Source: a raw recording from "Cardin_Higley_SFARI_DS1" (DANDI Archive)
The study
MeCP2 regulates gene expression; its loss causes Rett syndrome and its excess causes MECP2 duplication syndrome. Widefield calcium imaging of the neocortex in awake, head-fixed mice was collected to compare large-scale activity in control, MeCP2 knock-down and MeCP2 overexpression animals.

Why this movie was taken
It is one recording of many, from female knock-down mouse 20026 (CRISPR), and was not chosen for what it shows. Dorsal neocortex, both hemispheres from above; GCaMP (470 nm excitation) brightens with pooled neural activity, each pixel pooling many cells. The authors corrected for blood-flow effects. Left: fluorescence, fixed contrast, gamma 0.7. Right: dF/F against each pixel's clip mean, smoothed, from -1.7% (black) to +2.2% (white). Changes along the midline and rear veins are likely residual blood signal; mottling is noise. The excerpt is 59.7 s, 200 frames about 0.3 s apart, each averaging 3 raw frames (10 Hz); every 4th image line was used and enlarged. No motion or bleaching correction was added. The session included air puffs at unknown times. The wheel record shows running throughout (2 s means 8 to 24 cm/s); face movement is mid-range (40 to 62 on a 0-100 scale). Spatial scale not recorded; the view may be rotated or mirrored.

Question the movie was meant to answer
How does activity across the dorsal neocortex vary over time and between regions and hemispheres in an awake, running MeCP2 knock-down mouse?

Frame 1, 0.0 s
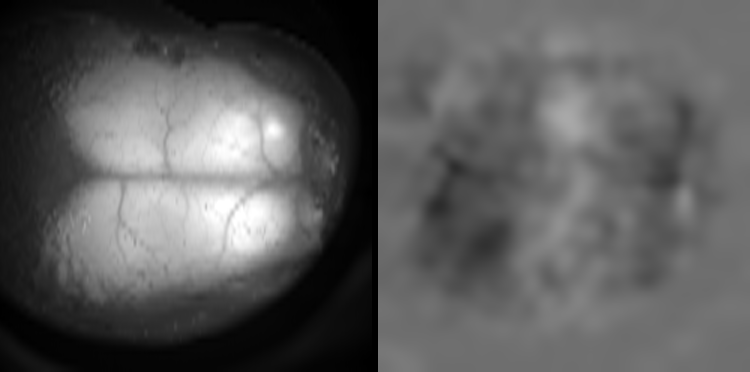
The dorsal neocortex of both hemispheres is seen from above, divided by the midline sinus, with branching surface vessels that absorb light. GCaMP brightens when calcium enters active neurons, so each pixel pools spiking and synaptic activity from many cells and their processes, smoothed over a few hundred milliseconds. In other mice, thalamic input, long-range cortical connections and arousal-linked cholinergic and noradrenergic input shape such activity, while callosal axons help matching areas in the two hemispheres rise together. MeCP2 binds methylated DNA and regulates transcription; its loss can disturb excitation, inhibition and synapses. The recording asks how regional and bilateral activity varies when it is knocked down, though one animal without a control cannot isolate that effect.

The mouse is running, so the cortex is probably in an aroused state. Activity is now close to its clip average and uneven: one mid-hemisphere patch is modestly raised, while the other hemisphere shows only a fainter band of raised signal near the midline and a depressed patch toward one end. The two sides are therefore not closely matched at this instant. The brighter areas of raw fluorescence probably reflect indicator expression or illumination as much as activity, and the dark edges near the vessels may be residual blood signal.

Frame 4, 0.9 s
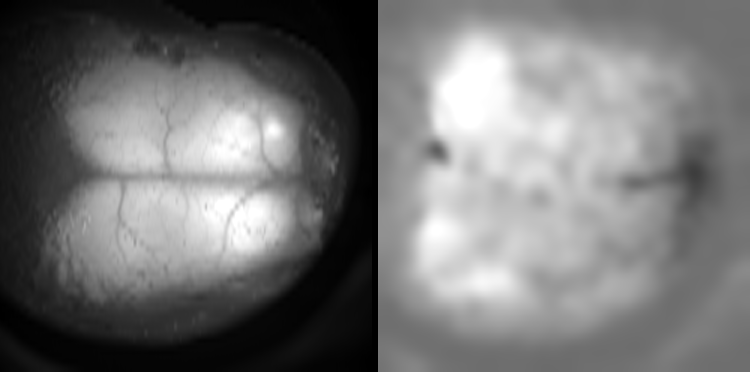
Activity rises across most of both hemispheres within about 0.6 s, led by a strong local response. After a brief dip at 0.3 s, deepest near vessels at both ends and so probably partly blood signal, both sides turn upward in the same 0.3 s sample, but one climbs further, at the end where the hemispheres diverge. By 0.9 s this patch is at the top of the range, and the other hemisphere has weaker, split patches at the same end, including where activity was depressed at the start.

The divergence suggests this end is posterior, which would place the patches in or near visual cortex. The shared onset fits common thalamic or arousal input, with callosal axons helping to match the sides. The weaker side began from a deeper trough and rose about two thirds as much, so unequal drive or local gain explains the difference better than slow spread across the callosum. The broad rise could reflect a surge in arousal, though residual blood or movement signal could add to it. Whether an air puff triggered it is unknown.

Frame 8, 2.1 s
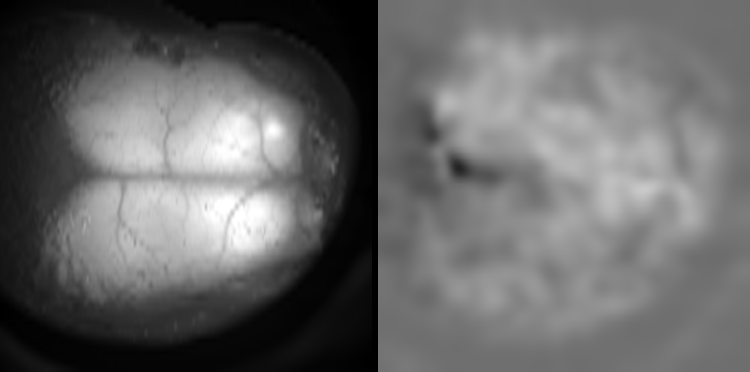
The cortex carries its rise forward into a broader peak and then quiets over about a second. The leading posterior patch slackens at 1.2 s while activity elsewhere holds or, in anterior cortex, still grows; at 1.5 s both hemispheres surge to a mean of about 1.7% above the clip average, filling a band from the posterior area to mid-hemisphere on the side that led before, with patchier activity opposite. By 1.8 s the mean has halved, more slowly on the leading side. At 2.1 s about a third of the peak remains, mostly in the leading hemisphere and in anterior cortex near the midline, while posterior cortex opposite is closest to average.

Both sides peak within one 0.3 s sample, as shared arousal or thalamic drive plus callosal coupling would produce, while local circuits probably set the unequal strength. Inhibition and withdrawal of drive probably end the burst, and calcium clearance and indicator unbinding shape its decay.

The dark Y at 1.8 s matches the sagittal sinus dividing into the transverse sinuses, supporting the posterior assignment. It is probably residual blood or brain-movement signal, not neuronal silence.

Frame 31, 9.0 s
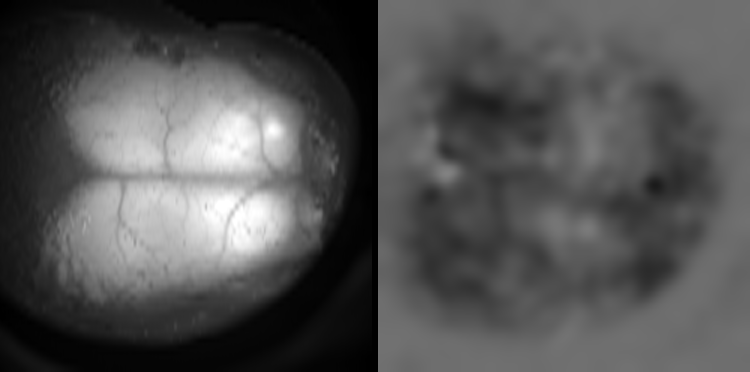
The cortex holds a modest bilateral active state for about 3 s, adds two brief posterior pulses, and then sinks below its average. From 2.4 to 3.0 s the large veins go dark and posterior cortex on the previously weaker side stays low. Both hemispheres are then raised by about 0.5% from 3.6 to 6.3 s, with the smallest rise in anterior-medial cortex late in the plateau; a bright strip along the midline near 5.4 to 5.7 s may be vascular.

At 6.9 and 7.5 s most of the cortex jumps to about 0.8 and 1.1%, strongest posteriorly on both sides, and it is back near average in the samples at 7.2 and 7.8 s. Shared visual, thalamic or arousal input could drive such pulses, but swings this large that reverse in 0.3 s are fast for a calcium indicator, so movement or residual blood signal probably exaggerates them.

Activity declines from 8.1 s and is lowest at 9.0 s, most strongly in posterior cortex, while mid-hemisphere areas on both sides are partly spared. These may be somatomotor areas recruited by running. The bilateral decline suggests loss of a common drive, and since running continues, stopping cannot explain it. Negative dF/F means less than this clip's average, not silence.

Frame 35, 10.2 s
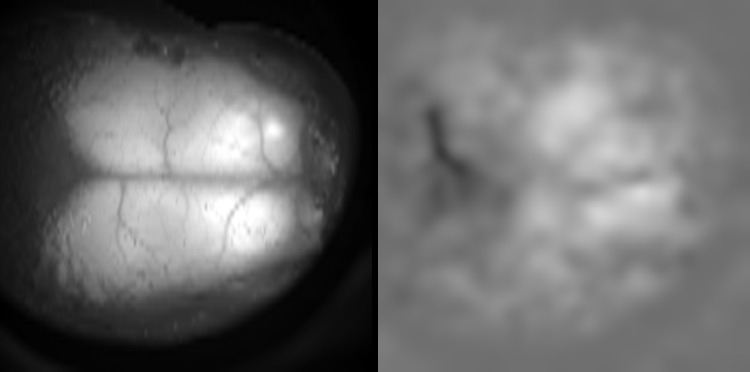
The cortex leaves its low state and enters a burst weighted toward the front, unlike the earlier posterior-led ones. Recovery is not smooth: activity returns near average at 9.3 s and dips again at 9.6 s. Central and anterior areas then rise slightly by 9.9 s, and by 10.2 s most of both hemispheres is above average. The strongest patches are mid-hemisphere on the side with the deeper posterior drop at 9.0 s, and anterior near the midline on the other side, probably somatosensory and motor territory.

Both sides rise together, which favours a shared thalamic or arousal drive, with frontal and motor circuits recruited more strongly. A change in running effort, whisking or an air puff could be responsible, but none is timed here.

The posterior margin darkens at 9.6 s, is darkest at 9.9 s and narrows to a vessel-shaped line at 10.2 s. This suggests blood or brain movement at the transverse sinus rather than neuronal suppression, so some of the posterior drop at 9.9 s may be vascular.

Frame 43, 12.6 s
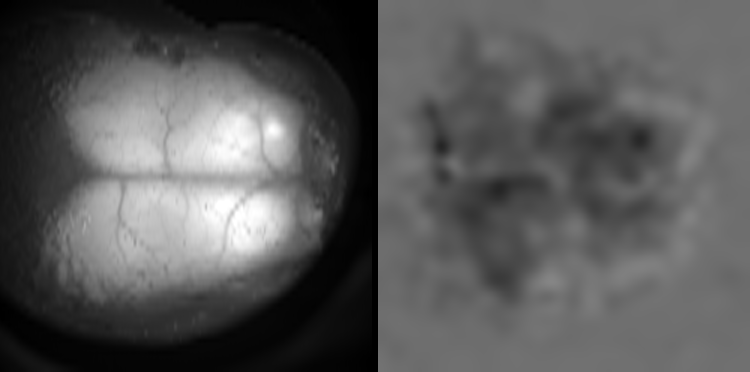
The cortex shifts its activity from front to back, then hovers around and below its average. The anterior burst flattens into a diffuse rise by 10.5 s. At 10.8 s posterior cortex, probably visual, is strongly active in one hemisphere (about 1.2%) and half as active in the other; by 11.1 s both posterior patches stand out, still unequal, while most other cortex is nearer average. Shared thalamic or arousal drive with unequal local recruitment fits. The sequence could be a spreading wave or separate recruitment; these frames do not settle which.

By 11.4 s the posterior activity has collapsed and central cortex is below average. Withdrawn drive and inhibition could contribute, but a fall within 0.3 s is fast for calcium-indicator decay, so residual blood or movement signal may add to it. The cortex then alternates between near-average samples (11.7 and 12.3 s) and below-average ones (12.0 and 12.6 s). This is not one settled low state, and swings reversing at each sample are more likely to include movement or blood signal than repeated shutdown of the network.

At 12.6 s the mid-hemisphere territory brightest at 10.2 s is among the low areas, so running does not hold it active continuously. The dark strip beside the posterior midline is probably vascular.

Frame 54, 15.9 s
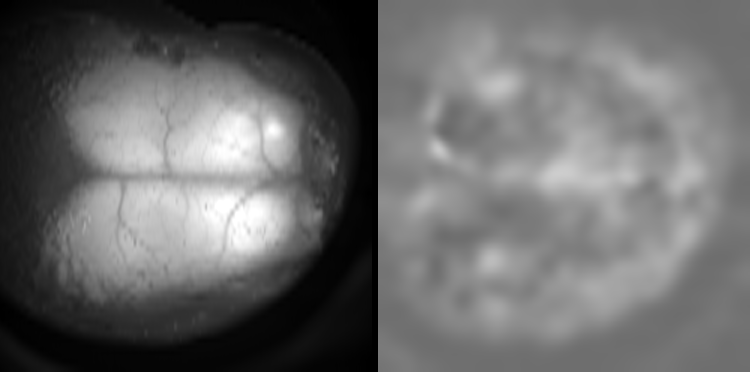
The cortex swings in and out of low samples and then recovers from front to back over about 2 s. Activity is low at 13.2 and 13.8 s but near average at 12.9 and 13.5 s; at 13.8 s it is lowest in posterior and central cortex of both hemispheres, while much of anterior cortex is less affected. A single-sample rise at 14.1 s is brightest over the posterior and anterior midline, so it is probably partly venous or movement signal.

The next change is sustained. From 14.4 to 15.0 s anterior cortex climbs to about 1% above average on both sides while posterior cortex stays low, and at 15.3 s a strong patch remains near the anterior midline, mainly in one hemisphere and probably in frontal motor cortex. By 15.9 s it has faded, posterior cortex is somewhat above average, and roughly mirror-placed patches have appeared farther back, probably in sensory cortex.

The order suggests frontal circuits were re-engaged first, perhaps by motor or arousal-linked input, with sensory areas following through corticocortical or thalamic routes. Separate recruitment fits equally well. The paired patches suggest shared drive or callosal coupling. The anterior rise spills beyond bright cortex, where scattered light, movement or residual blood signal may contribute; the midline band at 15.9 s may also be vascular.

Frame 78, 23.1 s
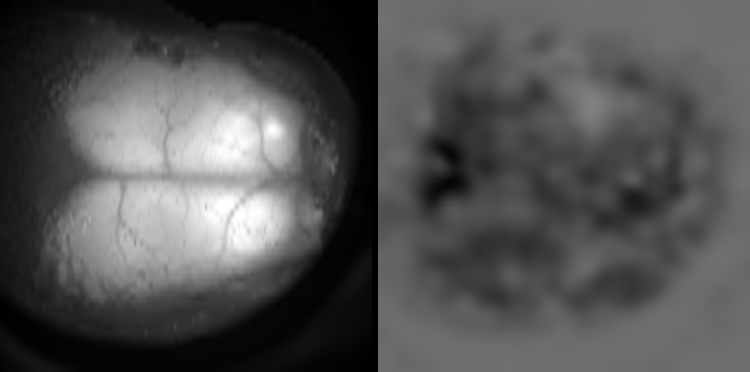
The cortex stays mostly above average for about 6 s in a run of short active episodes, then slides into a low state. Activity peaks at 16.2 s, strongest posteriorly in one hemisphere and along the midline, at 17.4 s, strongest in anterior cortex, and at 19.5 s, when both hemispheres are raised throughout. Between peaks the regions separate: at 17.1 s anterior cortex is raised mainly in one hemisphere while posterior cortex near the midline is reduced, and at 18.3 s a frontal patch in the other hemisphere is below average, so frontal motor areas are not tightly matched. A small posterolateral patch, probably sensory cortex, stays active on one side from about 18.3 to 19.2 s.

After a brief drop at 20.4 s the cortex is raised again from 21.0 to 21.6 s, then falls at 22.5 s and most deeply at 23.1 s. Shared arousal or thalamic drive, varying while the mouse runs, fits these bilateral changes. The 19.5 s rise extends into the dim rim beyond bright cortex, where scattered light from active cortex, movement or residual blood signal could produce it.

Mid-hemisphere areas on both sides are slightly raised at 22.8 s, and one stays near average at 23.1 s, so brief somatomotor recruitment is possible. The paired bright and dark strips at the anterior midline at 20.7 s, and the very dark posterior midline at 23.1 s, are probably vascular or movement signals.

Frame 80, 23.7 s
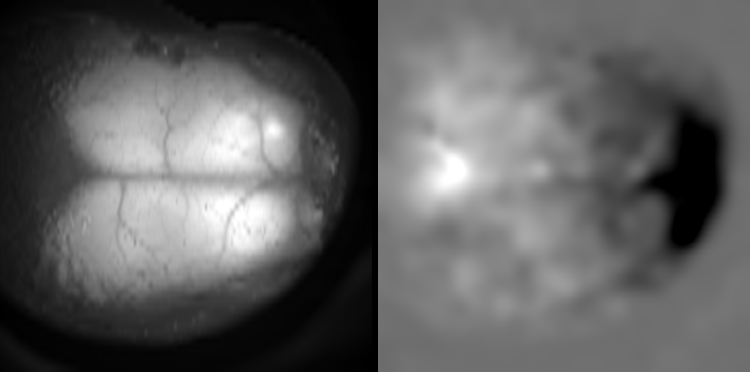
The cortex leaves its low state within about 0.3 s. By 23.4 s mid-hemisphere territory on both sides, probably somatomotor, is modestly above average, including the area spared at 23.1 s. By 23.7 s activity has extended into posterior cortex, about twice as strongly in one hemisphere, while anterior cortex is below average. The bilateral onset again fits a shared arousal or thalamic drive, with unequal local recruitment.

The largest changes are probably not neuronal. The posterior midline flips from very dark to saturated bright, while the anterior rim darkens at 23.4 s and becomes a very dark crescent with a midline prong at 23.7 s, mostly beyond bright cortex. In mice, rostral rhinal veins ring the olfactory bulbs there and drain into the sagittal sinus (PMC4466257). Opposite swings at the two ends suggest the brain shifted or venous volume changed, and either could exaggerate the posterior rise and anterior fall. The bright anterior midline patch at 23.4 s, gone by 23.7 s, is therefore suspect.

The same rim darkened at 0.3 s, just before the first burst. One event, such as a startle or strong body movement, perhaps to an air puff, could produce both the disturbance and the cortical rise, but no puff is timed here.

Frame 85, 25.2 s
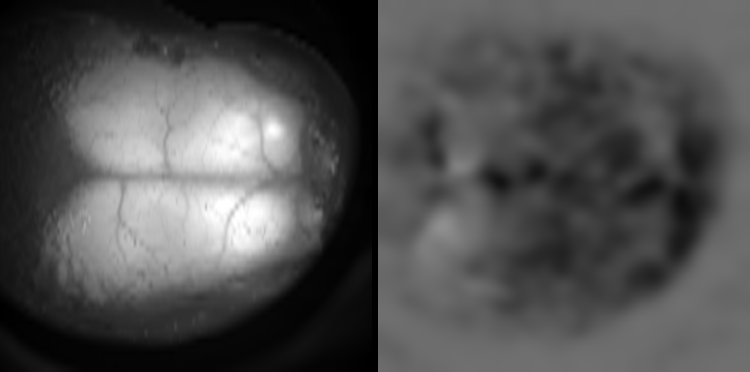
The cortex completes its burst and returns to a low state within about 1.5 s, while posterior dominance changes sides. At 24.0 s most of both hemispheres is above average, including anterior cortex, as a shared arousal or thalamic drive would produce. The posterior response strongest at 23.7 s is unchanged, but the other side has tripled and overtaken it. By 24.3 s the response persists there, probably in visual and retrosplenial cortex, while its counterpart has fallen to about half, and by 24.6 s to near average. Unequal input or local recurrent activity could sustain one side; spread through the callosum is possible but not shown.

The dark anterior crescent almost disappears by 24.0 s, too quickly for a neuronal cause and consistent with movement or venous blood. The posterior response outlasts it and extends across cortex, so it is probably largely neuronal, though its margin lies near the transverse sinus.

Central and anterior cortex falls first, and by 25.2 s most territory is below average, sparing that posterior area. Withdrawn drive fits, but delayed blood-volume change could deepen the drop, especially along the midline and anterior rim.

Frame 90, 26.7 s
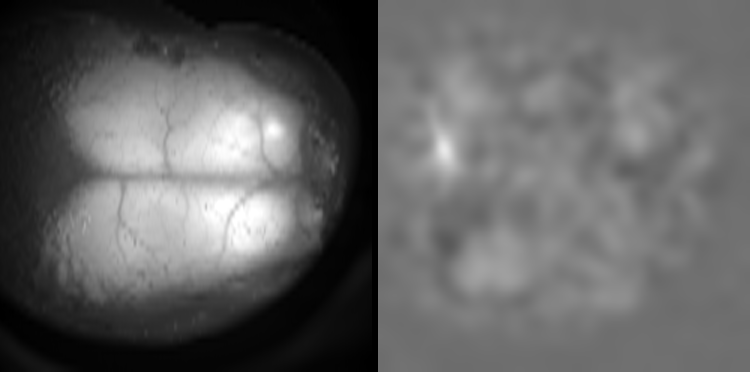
The cortex leaves its low state by fits and starts over about 1.5 s, without a strong burst. Central and anterior cortex stays low at 25.5 s while the posterior response persists in one hemisphere; by 25.8 s that response has faded. Activity reaches average at 26.1 s, falls back at 26.4 s as low as it was at 25.8 s, and is modestly raised over most of both hemispheres at 26.7 s. A weak return of shared arousal or thalamic drive, or easing inhibition, could underlie the net recovery, but the reversals at each sample suggest that movement or blood signal contributes to its steps.

The clearest cortical patch at 26.7 s lies in the same hemisphere as the earlier posterior response, but farther lateral and forward, probably in visual or neighbouring somatosensory cortex. Because that posterior territory fell below average in between, separate recruitment fits better than continuous spread. The other hemisphere shows only weaker patches.

The posterior midline swings from very dark to saturated bright, and the sagittal sinus brightens along much of its length at 26.1 s. That pattern points to venous blood or brain movement, not neurons.

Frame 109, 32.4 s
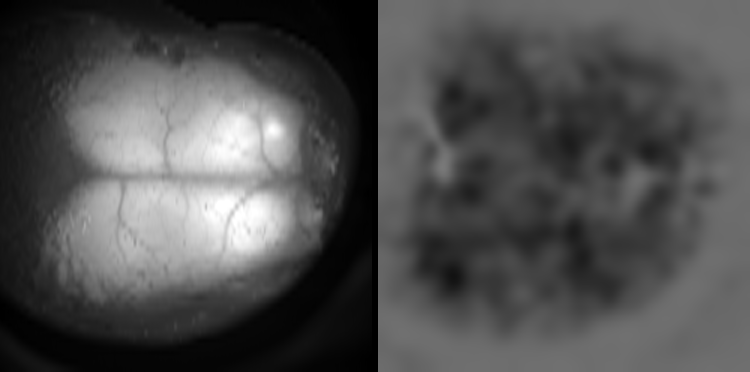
The cortex passes activity from back to front, rises broadly, hovers near average, then drops sharply. At 27.6 to 27.9 s posterior-medial cortex of one hemisphere, probably retrosplenial and medial visual, is active at about 0.6%, close to where the response persisted at 24.3 s. Its counterpart stays slightly below average, so local input or recurrent excitation fits better than a shared drive. From 28.2 to 29.4 s posterior cortex is low on both sides, while paired anterior areas, probably motor, hold at or just above average; because this contrast lasts more than a second, it is probably neuronal. It reverses the earlier front-to-back order, so recruitment has no fixed direction here.

From 29.7 to 30.3 s most of both hemispheres rises, strongest anteriorly at about 0.8%, as returning arousal or motor drive would produce, with posterior cortex of one hemisphere left out. Activity is then close to average from 30.6 to 32.1 s.

By 32.4 s every region has fallen by a similar amount, to about 0.8% below average, in one 0.3 s sample. Withdrawn drive is possible, but so uniform and quick a drop probably includes movement or residual blood signal. The posterior-edge swings at 28.5 and 30.6 s are probably venous or movement-related.

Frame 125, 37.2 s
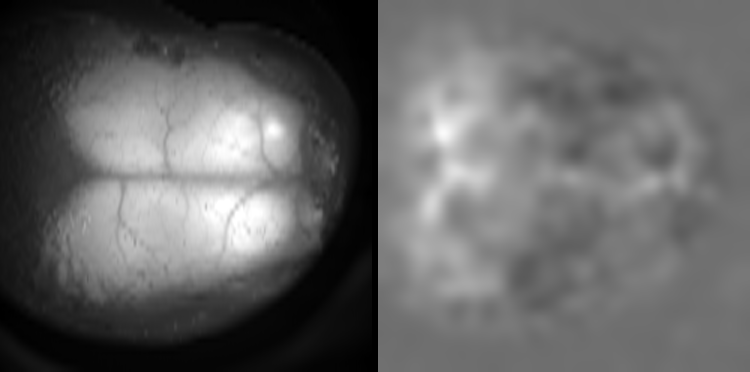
The cortex produces a focal, paired response and then falls into a deep bilateral trough. Activity is back near average by 32.7 s. At 33.3 and 33.6 s mid-hemisphere patches flank the midline, reaching about 1.5% on one side and 1.2% on the other, while much posterior and anterior territory is low. They probably lie in limb or trunk somatosensory and adjoining motor cortex. Their limited extent argues against a cortex-wide arousal surge; matched thalamic input, movement-related drive or callosal coupling fits better. A stride, body movement or air puff could supply it, but none is timed here. The stronger patch overlies a surface vein, but its partner does not and both are broader than vessels, so they are probably largely neuronal.

Only remnants persist at 33.9 s, as the whole cortex descends over three samples to about 1.3% below average at 34.5 s. This fits withdrawn drive or widespread inhibition, probably deepened by residual blood signal. The cortex touches average at 35.4 s and is low again until 36.6 s.

At 36.9 s the anterior rim darkens abruptly, as at 0.3 and 23.7 s. Posterior cortex begins to rise on both sides at the same time and is raised by 37.2 s, possibly visual recruitment, while central areas are near average. The brightest signal follows the transverse-sinus Y, so blood or movement accounts for part of it.

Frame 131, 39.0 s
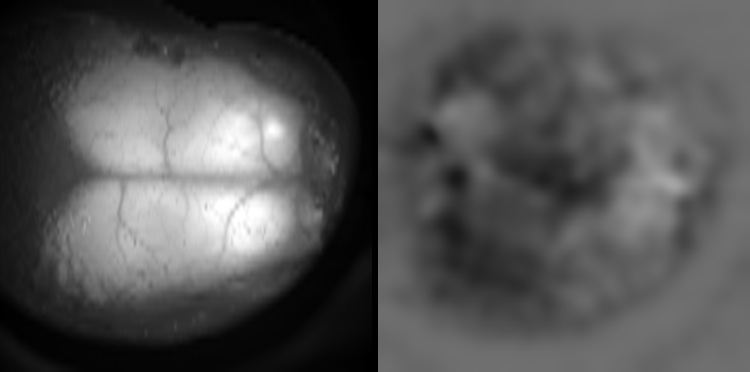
Posterior cortex produces a strong bilateral burst whose stronger side alternates, and activity then shifts to the front as the back falls quiet. The hemisphere that was slightly ahead at 37.2 s is overtaken at 37.5 s, when the other saturates the scale at about 1.5%. By 37.8 s the response has contracted to paired patches, probably in visual cortex, equal on the two sides. At 38.1 s the first side strengthens again to about 1.4% and is ahead. Shared visual or arousal-linked thalamic input could start both sides, with local recurrent activity setting how strongly and how long each responds. These patches sit off the sinus and last for at least three samples, so they are probably largely neuronal.

The posterior burst collapses by 38.4 s. By 38.7 s a band from mid-hemisphere to the anterior midline is active, mainly on the side that peaked at 37.5 s, probably in somatomotor cortex. Corticocortical spread or separate motor drive would fit, but central cortex shows no clear travelling front. By 39.0 s the anterior response is fading and posterior cortex on the side that peaked at 37.5 s is well below average. The dark midline and posterior-edge spots are probably venous.

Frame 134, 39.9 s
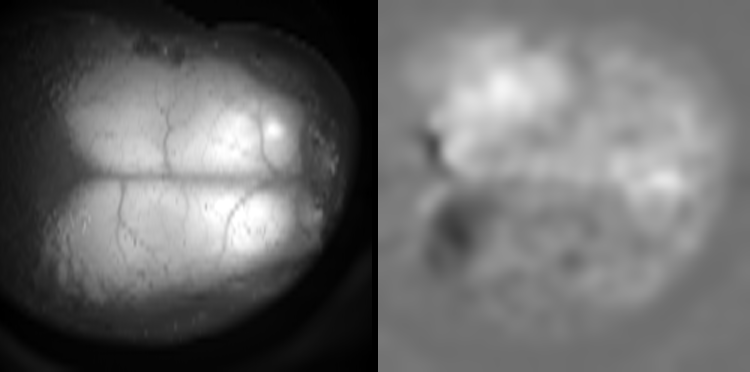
The cortex leaves its low state unevenly, ending with one hemisphere much more active than the other. At 39.3 s anterior areas rise on both sides, and posterior-medial cortex brightens on the side that was quieter in the last burst. By 39.6 s the opposite hemisphere has slipped back, and at 39.9 s the brightening side produces a strong posterolateral response, peaking within bright cortex, probably in lateral visual or neighbouring somatosensory areas. The jump takes about 0.3 s, with no clear front crossing from the posterior margin, so fresh local recruitment fits better than slow spread.

Activity steps down at the midline, and the posterior cortex that led at 37.5 s stays low. One-sided sensory input, such as unequal whisker or visual drive, is plausible; lingering inhibition could hold back the other side, and callosal coupling is evidently not enough to match them. The response spills into the dim rim, so scattered light, movement or blood signal may enlarge it. The anterior midline patch may be partly vascular.

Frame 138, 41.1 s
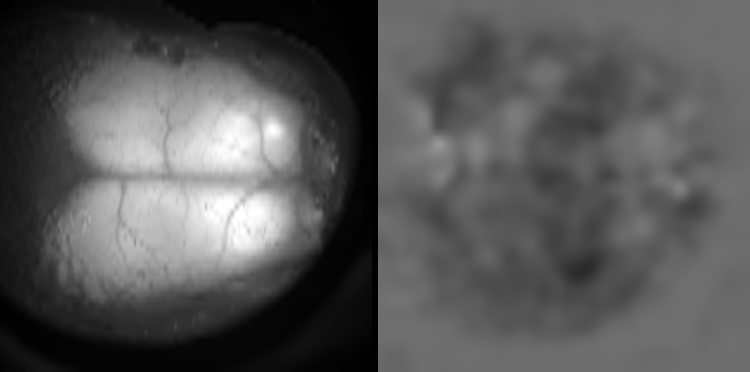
The cortex lets its one-sided response die away over about 1 s, then settles into a low state on both sides. At 40.2 s the posterolateral response is still strong but smaller. By 40.5 s it is a weaker patch with its peak slightly nearer the midline, and only a faint band remains at 40.8 s. This stepwise decline fits waning local firing plus calcium clearance and indicator unbinding. The medial shift could mean limited lateral spread, or simply faster decay at the lateral edge.

The opposite posterior cortex loses its local depression by 40.5 s without producing a matching burst, so any lingering inhibition there eased while drive stayed weak. Central cortex dips before the posterior response is gone, and by 41.1 s most of both hemispheres is below average, as withdrawal of shared arousal or thalamic drive would produce, perhaps deepened by residual blood signal.

The bright posterior-margin crescent at 40.8 s and the changing anterior midline spots are probably venous or movement-related.

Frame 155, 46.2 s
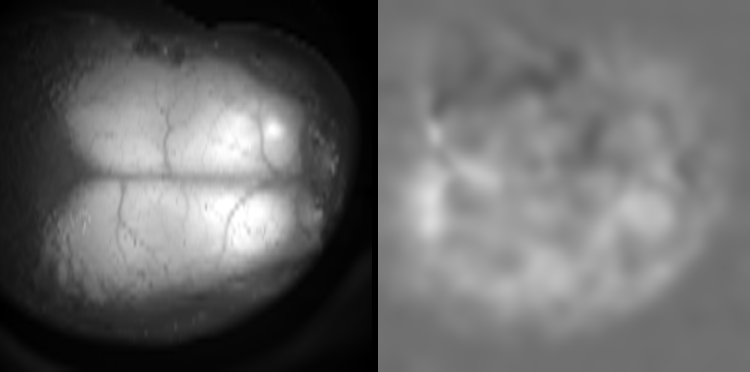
The cortex stays near average for about 2 s, sinks into a bilateral trough, and then recovers into a broad but lopsided active state. From 41.4 to 42.9 s overall activity is close to average and patchy, with posterolateral cortex in one hemisphere, probably visual, and anterior areas near the midline modestly raised late on. From 43.2 s most of both hemispheres falls, deepest in central, probably somatomotor, cortex at 43.8 s and in posterior cortex of one hemisphere at 44.1 s, with anterior cortex partly spared. The low state lasts until about 45.0 s and fits weak thalamic or arousal drive despite continued running.

The dark anterior crescent of 23.7 s recurs twice. At 42.0 s it comes with a bright posterior midline and no comparable burst follows. At 45.6 to 45.9 s it is as dark as at 23.7 s and broader; central cortex on both sides is already rising beneath it at 45.9 s, and by 46.2 s one hemisphere is raised from frontal motor to lateral, probably somatosensory, cortex, while the other rises less and stays low posterolaterally. A movement or startle that disturbs the rim may thus often, but not always, accompany cortical activation; whether a puff was involved is unknown.

Shared drive with unequal local recruitment fits the rise, although it may include blood signal or movement. The bright posterior Y follows the venous sinuses.

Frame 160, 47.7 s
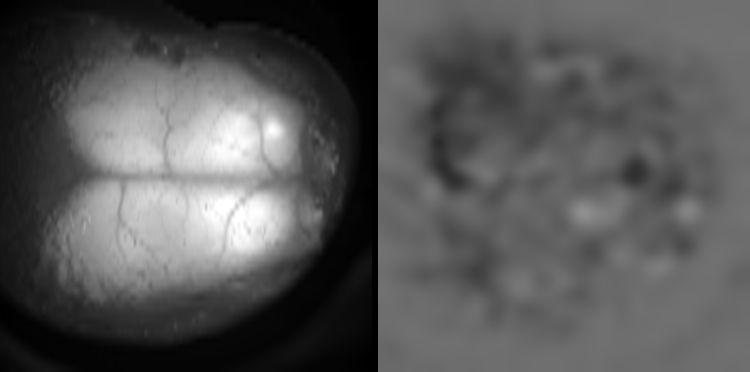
The cortex carries its lopsided active state to a brief peak, then drops it and settles into a mild low state. At 46.5 s most of both hemispheres is raised, most strongly from central to posterior cortex on the side already ahead, as shared arousal or thalamic drive with unequal local recruitment would produce. By 46.8 s that side's central cortex is below average, leaving a posterior-medial remnant, probably in visual or retrosplenial cortex, that fades by 47.1 s. Withdrawn drive fits, but most of the fall takes one 0.3 s sample, fast for indicator decay, so movement or residual blood signal probably exaggerated the peak, the drop or both.

Activity stays close to average through 47.4 s and sinks slightly by 47.7 s, sparing a small medial patch toward the front, possibly motor cortex but barely above the flicker. The opposite posterolateral cortex is low again from 46.8 s, so weak recruitment there outlasts the burst. The transverse sinus on that side turns from bright to dark at 46.5 s, which is probably venous.

